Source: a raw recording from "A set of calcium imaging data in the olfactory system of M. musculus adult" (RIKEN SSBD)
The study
In vivo two-photon GCaMP imaging at several levels of the adult mouse olfactory system, comparing activity during nasal airflow and during odors at several dilutions.

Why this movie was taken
It is one trial of a concentration series that also includes octylamine and no-odor blank trials. The mouse is alive and tracheotomized, with artificial sniffing, one cycle per 0.6 s (inferred). The indicator is GCaMP3 (brighter when calcium rises) in olfactory bulb mitral/tufted cells, probably their dendrites in glomeruli (inferred). The odor, from the file label 'Pna8100', is probably phenethylamine at 1:8100. Stimulus times are not recorded; onset at about 55 s is inferred from other trials in the series and may not hold exactly here. Both panels show the same 509 x 24 µm strip. Top: fluorescence, fixed contrast, lightly smoothed. Bottom: blurred dF/F against the mean of 48-53 s: black no change, red +30%, yellow +80%, white +150% or more, blue -25%, cyan -50%. Frames are 0.106 s apart, each the mean of 3 scans, covering 48.0-69.8 s of a 73 s recording. Motion and bleaching are not corrected. The trial was not chosen for its content and may be uneventful.

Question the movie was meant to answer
Does fluorescence in the strip change around the time of odor delivery or with the sniff cycle, and if so where, when and in which direction?

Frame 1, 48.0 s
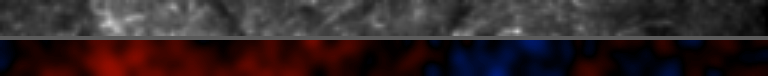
Mitral and tufted cells, the output neurons of the olfactory bulb, each send an apical dendrite into one glomerulus, where it receives glutamate from sensory axons that all express the same odorant receptor. That input depolarizes the dendritic tuft, calcium enters, and GCaMP3 brightens; periglomerular and other inhibitory interneurons can hold the tuft back or silence it. Sensory neurons also respond to airflow pressure, so artificial sniffing alone can drive the bulb rhythmically, as other work has shown. This trial asks what a dilute amine, probably phenethylamine, adds to or subtracts from that airflow-driven activity.

The strip crosses a mesh of fine bright processes split by darker gaps, consistent with dendritic neuropil of neighbouring glomeruli, though their borders cannot be drawn with confidence. Odor is presumably still seconds away, yet the tissue is not uniform: the neuropil around the brightest cluster of processes, and a broad stretch beside it, sits modestly above its own 48-53 s mean, while a patch past the midpoint sits slightly below. Neighbouring glomeruli are therefore probably at different points of ongoing or sniff-locked activity. One frame cannot separate that from slow drift or a small tissue shift, which would also produce opposite changes side by side.

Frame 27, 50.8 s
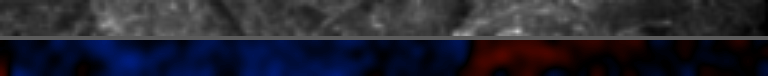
Mitral and tufted tufts are already being driven rhythmically before the presumed odor, most likely by airflow. Tufts around the brightest cluster and those of the broad stretch beside it rise and fall together, with crests at 48.1, 48.6, 49.3, 49.8 and 50.4 s and troughs between them at 48.4, 49.0, 49.6, 50.1 and 50.7 s. That is one cycle per inferred sniff. In the cluster each swing reaches about 10% either side of the mean, and in the broad stretch about half to two-thirds of that. In other work, sensory axons respond to airflow in about half of glomeruli (PMC13116878).

The territory past the midpoint adds a slower event of its own. Its tufts sit slightly below their mean through 49.7 s, rise in two sniff-spaced steps to about 15% above it at 50.5 s, and are still about 5% up at 50.8 s, while the cluster is back in a trough. This supports a separate glomerulus, probably receiving a brief burst of input over two sniffs. The tissue shows no sideways sway at the sniff rate, so lateral movement explains little; focal movement is not excluded.

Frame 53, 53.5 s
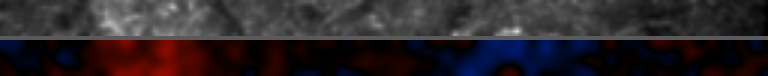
Airflow-locked drive continues at steady strength in the tufts of the cluster and the broad stretch. Their calcium crests near 51.1, 51.7, 52.2, 52.9 and 53.5 s and reaches troughs near 51.4, 52.0, 52.5 and 53.2 s, again about one cycle per inferred sniff. The cluster moves between roughly 10% below and 5-10% above its mean, with small parts near 20% above at 53.5 s, no stronger than in earlier sniffs.

The broad stretch usually swings with the cluster but is not a copy of it. It dips only about 2% at 52.5 s, when the cluster falls by about 10%, and it hardly joins the 53.5 s crest. The two are therefore probably different glomeruli sharing one airflow rhythm, with input or inhibition that varies separately from sniff to sniff.

Past the midpoint, the neuropil loses its brief rise by about 50.9 s, makes a smaller sniff-sized bump at 51.1 s and drifts to about 5% below its mean from 52.6 s. The burst there has ended, perhaps through withdrawal of input or slower inhibition. Its opposite sign to the cluster at 53.5 s argues against uniform movement. No territory yet shows anything that could be called an odor response.

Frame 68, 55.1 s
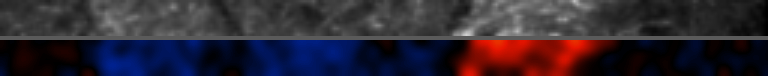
Mitral/tufted tufts in the territory past the midpoint have just switched on, consistent with strong receptor input to one glomerulus. They hover at or below baseline through 55.0 s, then within about 0.1 s rise to nearly 20% above it on average at 55.1 s, with parts reaching 30-35%. The rise fills the neuropil up to the dark gap and spares the tissue beyond, as expected if one glomerulus's sensory axons fire together. Its speed fits odor arriving within one sniff and matches the inferred onset, but a single time point cannot exclude a spontaneous burst like the weaker one near 50.5 s. Individual processes brighten where they lie, so sideways movement is an unlikely cause.

The cluster and the broad stretch keep the airflow rhythm, with troughs at 53.7, 54.3 and 55.1 s and crests between. The responding territory shared the first two troughs weakly, so all three probably feel the same sniff. The cluster's 55.1 s trough, about 8% below its mean, is no deeper than earlier ones, giving no evidence yet of lateral inhibition.

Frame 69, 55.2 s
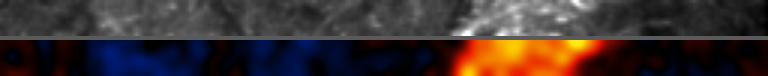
Calcium is still climbing in the tufts of the responding glomerulus: within about 0.1 s the average signal more than doubles, from nearly 20% to about 50% above its mean, and its strongest parts reach 65-90%. GCaMP3 lags and sums calcium, so the rise probably reflects continuing depolarization by receptor axons, perhaps with mitral/tufted spiking, plus indicator lag.

The same processes brighten in place, and the active area hardly widens. This supports recruitment within one glomerulus rather than spread to neighbours or tissue movement. The rise is shared but uneven: neuropil at both flanks leads, while a patch in the interior lags yet also climbs. Dendrites there may receive weaker input, or the patch may hold fewer labelled processes.

The cluster and broad stretch remain slightly below their mean, with the dip easing rather than deepening as the responder climbs, so lateral inhibition has no support at this moment. Odor remains the likely trigger, but persistence across sniffs is untested.

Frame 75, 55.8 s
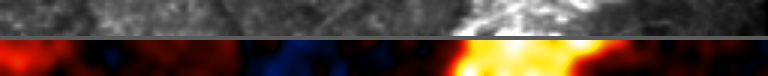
The responding glomerulus received a second volley of excitation, as expected if its sensory axons fire again with the next sniff. After a small peak near 65% at 55.3 s, calcium in its mitral/tufted tufts sagged to about 47% above baseline by 55.5 s, then climbed to about 100% by 55.8 s. The two peaks lie about one inferred sniff apart. Calcium clears only partly between them, so the second builds on the first. This persistence weakens the spontaneous-burst explanation, and the active area still barely widens.

Meanwhile the cluster loses a sniff-linked crest for the first time. It should have peaked near 55.2-55.3 s but stayed about 6% below its mean, fell to about 13% below at 55.6 s, and recovered only by 55.8 s; the broad stretch's crest is also blunted. A blank trial of the same series keeps its crest at this time, while two octylamine trials in which the same responder is excited also lose it. Brief inhibition driven by the active glomerulus is therefore plausible, though reduced sensory input would look the same.

Neuropil on the cluster's far side starts rising at about 55.4 s and reaches about 20%, with parts near 30%. This may be a weaker, slower glomerular response.

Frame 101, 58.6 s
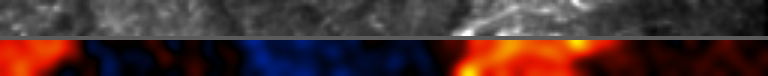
Two glomeruli are now active with different time courses, both pulsing with the sniff. In the first responder, calcium in the mitral/tufted tufts declines in steps: successive crests reach about 103, 97, 87, 71 and 70% above baseline from 55.8 to 58.3 s, and the troughs between them sink from about 70% to 40% by 58.6 s. Receptor adaptation or feedback inhibition from periglomerular cells probably trims the drive, because crests and troughs fall together. The interior sags most in the troughs while the flanks hold up.

The neuropil on the cluster's far side climbs as the first declines. Its crests grow from about 23% at 55.9 s to nearly 40% at 58.4 s, with parts near 50%, and its troughs rise too, ending at the dark gap before the cluster. It is probably a second glomerulus with slower input. The opposite trends argue against waning odor or bleaching as the sole cause. A blank trial also drifts up there, to about 20% at its highest, so only the excess is likely odor-driven.

The cluster has regained its sniff crests, so its loss at onset was brief. The broad stretch still crests only 1-3% above its mean, lower than before the odor, while its troughs are unchanged. Mild inhibition there is possible but small.

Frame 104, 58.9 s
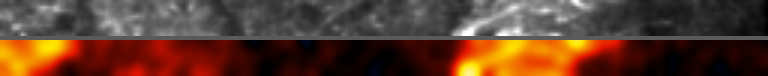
The sniff cycle is modulating both odor-active glomeruli, probably through another volley from their sensory axons. In the first responder, calcium in the mitral/tufted tufts climbs from about 40% to just over 60% above baseline at 58.8 s and has begun to fall by 58.9 s. This crest comes five inferred sniffs after the surge at 55.8 s yet reaches little more than half its height, so the sniff trough at 58.6 s lies on top of a real decline in drive, through adaptation, feedback inhibition or both.

The second glomerulus climbs from about 33% to 57%, its strongest signal so far, with its core reaching 75-80%. Its slow buildup therefore continues beneath the rhythm. It peaks about 0.1 s after the first responder, as does its neighbour, the cluster, which rises from baseline to about 16%. The broad stretch recovers from about 5% low to slightly above its mean.

The first responder's lead means the two are not simply flashing together, as a shared focal shift would make them. The tissue beyond the first responder stays nearly flat, and the processes brighten in place.

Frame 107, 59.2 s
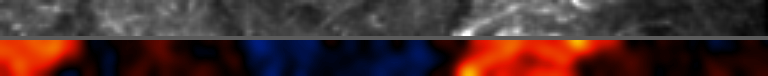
The sniff-locked volley is ending, and calcium in both odor-active glomeruli is falling toward the next trough. In the first responder, the mitral/tufted tufts drop from about 56% to 34% above baseline, mostly by 59.1 s. This trough comes one inferred sniff after the one at 58.6 s and is somewhat lower, so the excitation is sustained between sniffs but still waning. The flanks again stay highest while the interior sags. The second glomerulus falls from 57% to about 37%, a slightly higher trough than its last, so its buildup continues.

The cluster returns to about 3% above its mean and the broad stretch slips to about 4% below it, no deeper than earlier dips. That fits airflow drive fading between sniffs better than new lateral inhibition.

Relative to their own brightness, the two responders and the cluster dim by broadly similar fractions, so shared focal movement could add to the rhythm. The first responder, however, turned down before the others, and its troughs sink while the second's rise, which movement alone would not produce.

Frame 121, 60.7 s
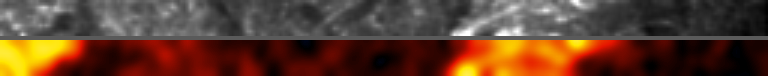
The second glomerulus is still building its response while the first has settled onto a lower plateau, so the two probably receive input from receptors with different sensitivity or kinetics. In the second, calcium in the mitral/tufted tufts rises at every crest, from about 57% above baseline at 59.5 s to 67% at 60.2 s and 74% at 60.7 s, with its core near 90%, and its troughs rise as well, from about 37% to 49%. It now exceeds the first responder. There, crests hold at about 53% and troughs at about 26-34%, roughly half the early response, so the earlier decline has largely levelled off. Slowly building and adapting patterns also occur in the glutamate input that mitral/tufted dendrites receive in other experiments, where calcium and glutamate patterns match closely (PMC8059884).

Both rise and fall once per inferred sniff, and shared movement may contribute to that rhythm. It does not explain why only one glomerulus ramps across crests and troughs.

The cluster keeps swinging between about baseline and 13-14%. The broad stretch dips about 4-5% at first and crests at about 7% by 60.7 s, as high as before the odor, so any mild suppression there is fading.

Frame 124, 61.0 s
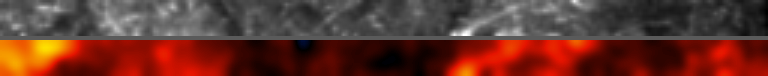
The two odor-active glomeruli are losing calcium after the last volley, while less active tissue starts to rise. In the first responder, signal in the mitral/tufted tufts falls steadily from about 53% to 27% above baseline, with the flanks again holding highest. The second glomerulus holds its crest slightly longer, near 74% at 60.8 s, and still averages about 55% at 61.0 s, with its core at 70-80%, so its sustained drive probably persists.

The cluster, about 7% above baseline at 60.9 s, jumps to about 21% in the last frame, higher than any of its earlier sniff crests. Tissue at the far end beyond the first responder, which had crept up only to about 5% during the response, jumps to about 15% at the same moment. This could be weak, differently phased input or a separate event reaching several territories; specks appearing in that dim neuropil would also fit a local focal shift, and one time point cannot decide. Opposite directions across territories argue against a single uniform movement.

The broad stretch dips slightly at 60.9 s and then rises to about 6%, giving no sign of lasting inhibition.

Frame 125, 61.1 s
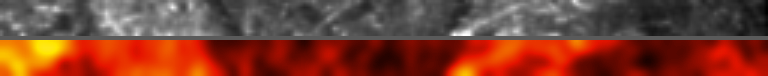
Excitation is now spreading through tissue that barely responded to the odor, most strongly in the cluster. Calcium in its mitral/tufted tufts climbs from about 21% to 38% above baseline within 0.1 s, far beyond its earlier sniff crests of 10-16%. Processes brighten in place. The dark gap and the broad stretch also rise, to about 15%, and the far tissue holds near 17%, so its jump was not single-frame flicker. A sniff crest is due at about this time, but its size and spread are new.

A similar rise appears in the cluster, broad stretch and far tissue at about the same time in an octylamine trial of the same dilution, and not in a blank trial. It is therefore probably linked to the end of odor delivery, as release from inhibition or as input evoked by odor removal, rather than to airflow alone. Delivery times are not recorded, so this stays inferred, and the rise must survive the next trough to count.

The first responder turns up from its trough by only about 8 percentage points, and the second glomerulus is near 60%, with its core near 80%. These unequal changes argue against focal movement as the sole cause, although nearly all territories rising together leaves it a contributor; sideways displacement is negligible.

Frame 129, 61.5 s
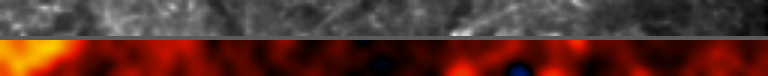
The first responder is losing its sustained excitation, as expected if the odor has gone, while its neighbours hold a new raised level. The first responder's last sniff-linked crest is small, about 39% above baseline at 61.2 s, and by 61.5 s its mitral/tufted tufts average about 14%, well below the 26-34% troughs of its plateau. Its flanks again fall least, and a small interior patch dips below baseline. Odor offset is the simplest cause; receptor adaptation or feedback inhibition could contribute. The second glomerulus reaches its highest crest, about 75%, at 61.3 s and falls to just above 50% by 61.5 s, so it too is beginning to lose drive, but from a later peak.

The cluster crests at about 43% at 61.2 s, then drops to about 16% at 61.5 s. That trough still stands well above every earlier one, most of which lay at or below baseline, so the rise passes the persistence test: a sniff swing now rides on a raised baseline. The broad stretch behaves alike, cresting near 21% and staying about 6% up at its trough. The far tissue fades from 17% to 11%. Release from inhibition or input evoked by odor removal could explain this; sniff timing alone would not lift the troughs.

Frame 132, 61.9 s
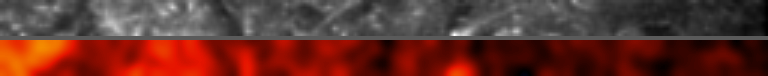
The first responder has lost its odor drive while the airflow rhythm carries on around it. Calcium in its mitral/tufted tufts sinks from about 14% to 8% above baseline by 61.9 s, with no sniff crest. Only the flank beside the dark gap stays higher, near 20-30%, while the small interior dip returns to baseline. In contrast, the cluster climbs from 16% to about 27%, one sniff after its last peak, and the broad stretch reaches about 16%. The missing rebound in the first responder therefore suggests that its sensory axons no longer fire strongly with each sniff, not that sniffing has stopped. These opposite directions again argue against uniform movement.

The cluster and broad stretch still crest about twice as high as they did on airflow before the odor, so the excitation that began at 61.0 s is decaying over several sniffs rather than ending at once.

The second glomerulus also weakens, from just above 50% to about 41%, with no clear sniff-linked rise. Its drive has dropped sharply since 61.3 s, so loss of odor input with slower decline now fits both glomeruli, though adaptation remains possible. The far tissue fades to about 8%.

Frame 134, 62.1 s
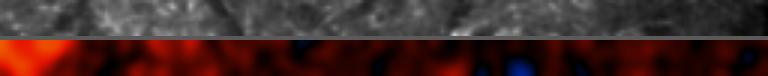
The airflow-driven volley ends and every territory falls toward the next trough, but the second glomerulus keeps the clearest residual calcium. The cluster's mitral/tufted tufts drop from about 27% to 10% above baseline, close to a trough one inferred sniff after the one at 61.5 s, so the rhythm continues. That trough is lower than the last but still above the pre-odor ones, so the raised baseline is fading, not gone. GCaMP3 signals fell over about 0.22-0.25 s in heart muscle cells (PMC4630588), so this 0.2 s fall is compatible with sensory drive simply stopping, without needing focal movement.

The second glomerulus sinks from about 41% to 31%, more slowly than the cluster, consistent with weak remaining input. The first responder is now near baseline, and its last raised flank fades to about 10%. Its small interior patch dips again, to roughly 13% below baseline at its lowest. This patch also dipped at 61.5 s, so it probably follows sniff phase; local inhibition after the odor or a slight focal shift could cause it. The broad stretch falls to about 5%, without suppression.

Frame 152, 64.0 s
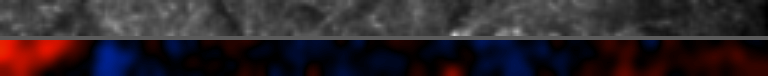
The bulb is settling back toward airflow-driven activity, though the second glomerulus probably still receives some excitation. The cluster's mitral/tufted tufts crest at 62.4, 63.0 and 63.6 s, matching the 0.6 s sniff, at about 22, 16 and 10% above baseline, while the troughs sink from about 8% to 4% below. The swing itself changes little; the baseline beneath it drains away over about two seconds. The broad stretch follows the same course with crests of about 14-15% falling to 11%. So the excitation that began at 61.0 s is ending smoothly, and neither territory is inhibited.

The second glomerulus declines only from about 31% to just under 20%, with small sniff-linked crests near 35% at 62.5 and 63.2 s. GCaMP3 signals clear within a fraction of a second in other cells (PMC4630588), so slow indicator clearance cannot account for this, and lingering receptor input is more likely.

The first responder stays within a few percent of baseline, its pre-odor range, so after-odor inhibition is unproven. The cluster's edge facing the second glomerulus dips progressively deeper at troughs, to about 10% below baseline, but that only restores its pre-odor trough depth.

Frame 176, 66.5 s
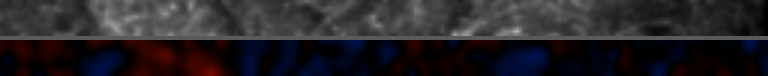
The second glomerulus finally loses its lingering excitation, ending the last clear odor-related signal. Its mitral/tufted tufts first rebound, from about 20% to 35% above baseline at 64.4 s, and the same small processes brighten in place. A renewed rise is not passive calcium clearance, so this supports residual receptor input. The signal drops to about 16% by 64.7 s, crests weakly near 21% at 65.1 and 65.5 s, then falls to about 10% at 66.1 s and near baseline at 66.5 s.

The cluster and broad stretch keep the regular airflow rhythm, cresting together near 64.3, 64.9, 65.4 and 66.0-66.1 s at about 10% and fading to 4-5%, with troughs between. Their baseline has returned to its pre-odor level or slightly below. The second glomerulus falls at 66.1 s while they rise, arguing against shared movement for its decline.

The cluster's edge dips no deeper than before the odor, so inhibition there has no support. The first responder averages within about 5% of baseline, with its interior slightly lower, and briefly rises above baseline at 66.1 s; lasting after-odor inhibition remains unproven.

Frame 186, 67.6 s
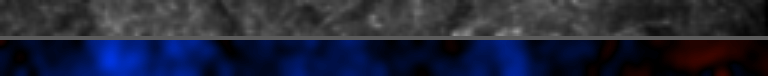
The odor-driven excitation has largely gone, and the airflow rhythm again dominates the bulb. Peaks near 66.7 and 67.3 s and troughs at 67.0 and 67.6 s are each one inferred sniff apart. The peaks differ by territory: the cluster's mitral/tufted tufts reach about 10% above baseline at the first, whereas the broad stretch leads at the second, at about 7% beside the dark gap, while the cluster only regains baseline. Sensory input or local inhibition probably varies between sniffs.

The second glomerulus shows one last small rise, to about 6% at 66.8 s, and ends just below baseline.

At 67.6 s the cluster averages about 13% below baseline, its edge about 17% below, and the broad stretch and first responder about 5-6% below. Low sensory drive could cause this, perhaps on top of bleaching or focal movement. A blank trial of the same series reaches cluster troughs as deep in its last seconds, so no after-odor inhibition need be invoked. The far tissue stays about 2% up, arguing against uniform dimming.

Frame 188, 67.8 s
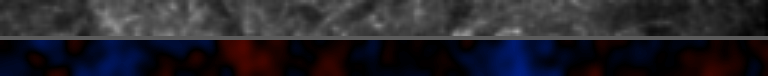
The next airflow-driven volley is probably recruiting the bulb again, so the widespread trough at 67.6 s was brief rather than the start of lasting after-odor inhibition. Calcium in the cluster's mitral/tufted tufts recovers from about 13% to 3% below baseline, and its edge from about 17% to 6% below. This begins within 0.1 s, in step with the inferred sniff. Bleaching cannot explain such a reversal, though focal movement still could contribute.

The broad stretch again leads beside the dark gap, climbing from about 6% below to 3% above baseline by 67.8 s, with small parts near 10%. Repeating the 67.3 s pattern hints at stronger airflow input there, but a slight shift of the gap's border could mimic it.

The first responder's interior patch barely recovers, staying about 9-10% low. Local inhibition or reduced airflow drive is possible, but earlier dips were similar. The second glomerulus stays near baseline, with no renewed odor response.

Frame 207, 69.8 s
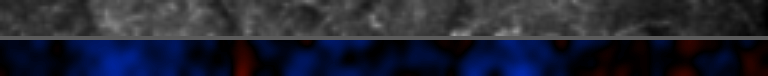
The bulb stays under weak airflow-driven modulation, with no sign that either odor response returns. The rhythm is as regular as before the odor: the cluster's mitral/tufted tufts crest near 67.9, 68.4, 69.0 and 69.6 s and reach troughs near 68.2, 68.7 and 69.4 s, about one inferred sniff apart. The broad stretch beside the dark gap gives the highest crests, about 10% above baseline at 68.5 and 69.0 s with small parts at 15-19%, which suggests stronger airflow input there, or less inhibition, than in the cluster.

The cluster falls about 10% below baseline at troughs, its edge about 14%, and its crests only just regain baseline. A blank trial sinks by a similar amount in its last seconds, so slow bleaching or drift is the simplest explanation and lasting after-odor inhibition remains unproven.

The first responder's interior patch stays roughly 5-15% low, locally about 20%, even when its neighbours recover. Because a small bright process there fades at 68.7 and 69.2 s and then reappears, a local focal shift now seems likelier than inhibition. The second glomerulus stays near or slightly below baseline.

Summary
Mitral and tufted cells send dendritic tufts into glomeruli, where receptor-specific sensory axons excite them, interneurons restrain them and calcium entry brightens GCaMP3. Throughout the trial, the tufts of the bright cluster and the broad stretch pulse together every 0.6 s, by about 10% and 5% either side of their mean, consistent with airflow drive. At 55.1 s one territory past the midpoint, probably one glomerulus, switched on. It reached about 100% above baseline by 55.8 s after two climbs one sniff apart, declined over seven sniffs to crests near 53%, held there until 60.7 s and was near baseline by 62.1 s. The cluster lost one sniff crest at onset. A second territory, beyond the cluster, rose from about 55.4 s, ramped across successive sniffs to about 75% at 61.3 s, and faded unevenly until about 66.5 s. The two probably receive input from different receptors. From 61.0 s, as the first responder failed, the cluster rose to about 43%, the broad stretch to 21% and the far tissue to 17%; the raised baseline in the cluster and broad stretch drained away over about three seconds. By 69.8 s most tissue lay at or slightly below baseline, as in a blank trial. Percentages are territory averages and are underestimates, because detector offset was not subtracted.

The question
Answered for this trial, with timing still inferred. Fluorescence rises in two territories near the inferred odor onset: past the midpoint from 55.1 s (strongest at 55.8 s) and beyond the cluster from about 55.4 s (strongest at 61.3 s). In a blank trial of the series the first territory stays within about 10% of baseline and the second reaches at most 20%, so both are likely odor responses, the second's first two seconds less securely. Octylamine at the same dilution excites both too, so they are not specific to phenethylamine. Downward changes are small: a missing cluster crest at 55.2-55.6 s and slightly low crests in the broad stretch until about 60 s. The 0.6 s rhythm is clear in both this trial and the blank, and no sideways movement follows it. Without a sniff trace, locking to airflow is very probable rather than shown, and focal movement is not excluded. Lasting inhibition after the odor is not demonstrated.

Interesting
1. The two responders differ in kinetics: one rises abruptly and declines to half, while the other ramps to the end and outlasts it by about four seconds. Receptors of different affinity, or different presynaptic inhibition, could explain this. I am sure of the difference, unsure of the cause; similar adapting and slowly building patterns occur in glutamate input to these cells (PMC8059884). Test: repeat across concentrations with recorded odor timing, and image sensory-axon calcium or glutamate release in the same glomeruli.

2. The cluster is briefly suppressed at onset and excited from 61.0 s. A similar pair of events appears in octylamine at the same dilution and not in the blank. Inhibition from active glomeruli and its release at odor offset could explain both. Confidence is moderate that they are odor-linked, low for the mechanism; strong lateral inhibition is sparse in other work (PMC6367436). Test: record valve timing, vary odor duration, and block GABA receptors locally.

3. During the response, the first responder's sniff crests lead the cluster's by about 70 ms; in octylamine at the same dilution it leads by about the same, and in the blank it does not. Odor may therefore advance the phase of the airflow rhythm in that glomerulus. Confidence is moderate, as frames are 106 ms apart. Test: faster imaging with a sniff trace, over many trials.

4. Within the first responder, the flanks hold up in the troughs while the interior sags and later dips below baseline. Tufts of different mitral or tufted cells may receive unequal input or inhibition. Confidence is low, since a focal shift could mimic the late dips. Test: sparse labelling, a calcium-independent reference fluorophore and volumetric imaging.

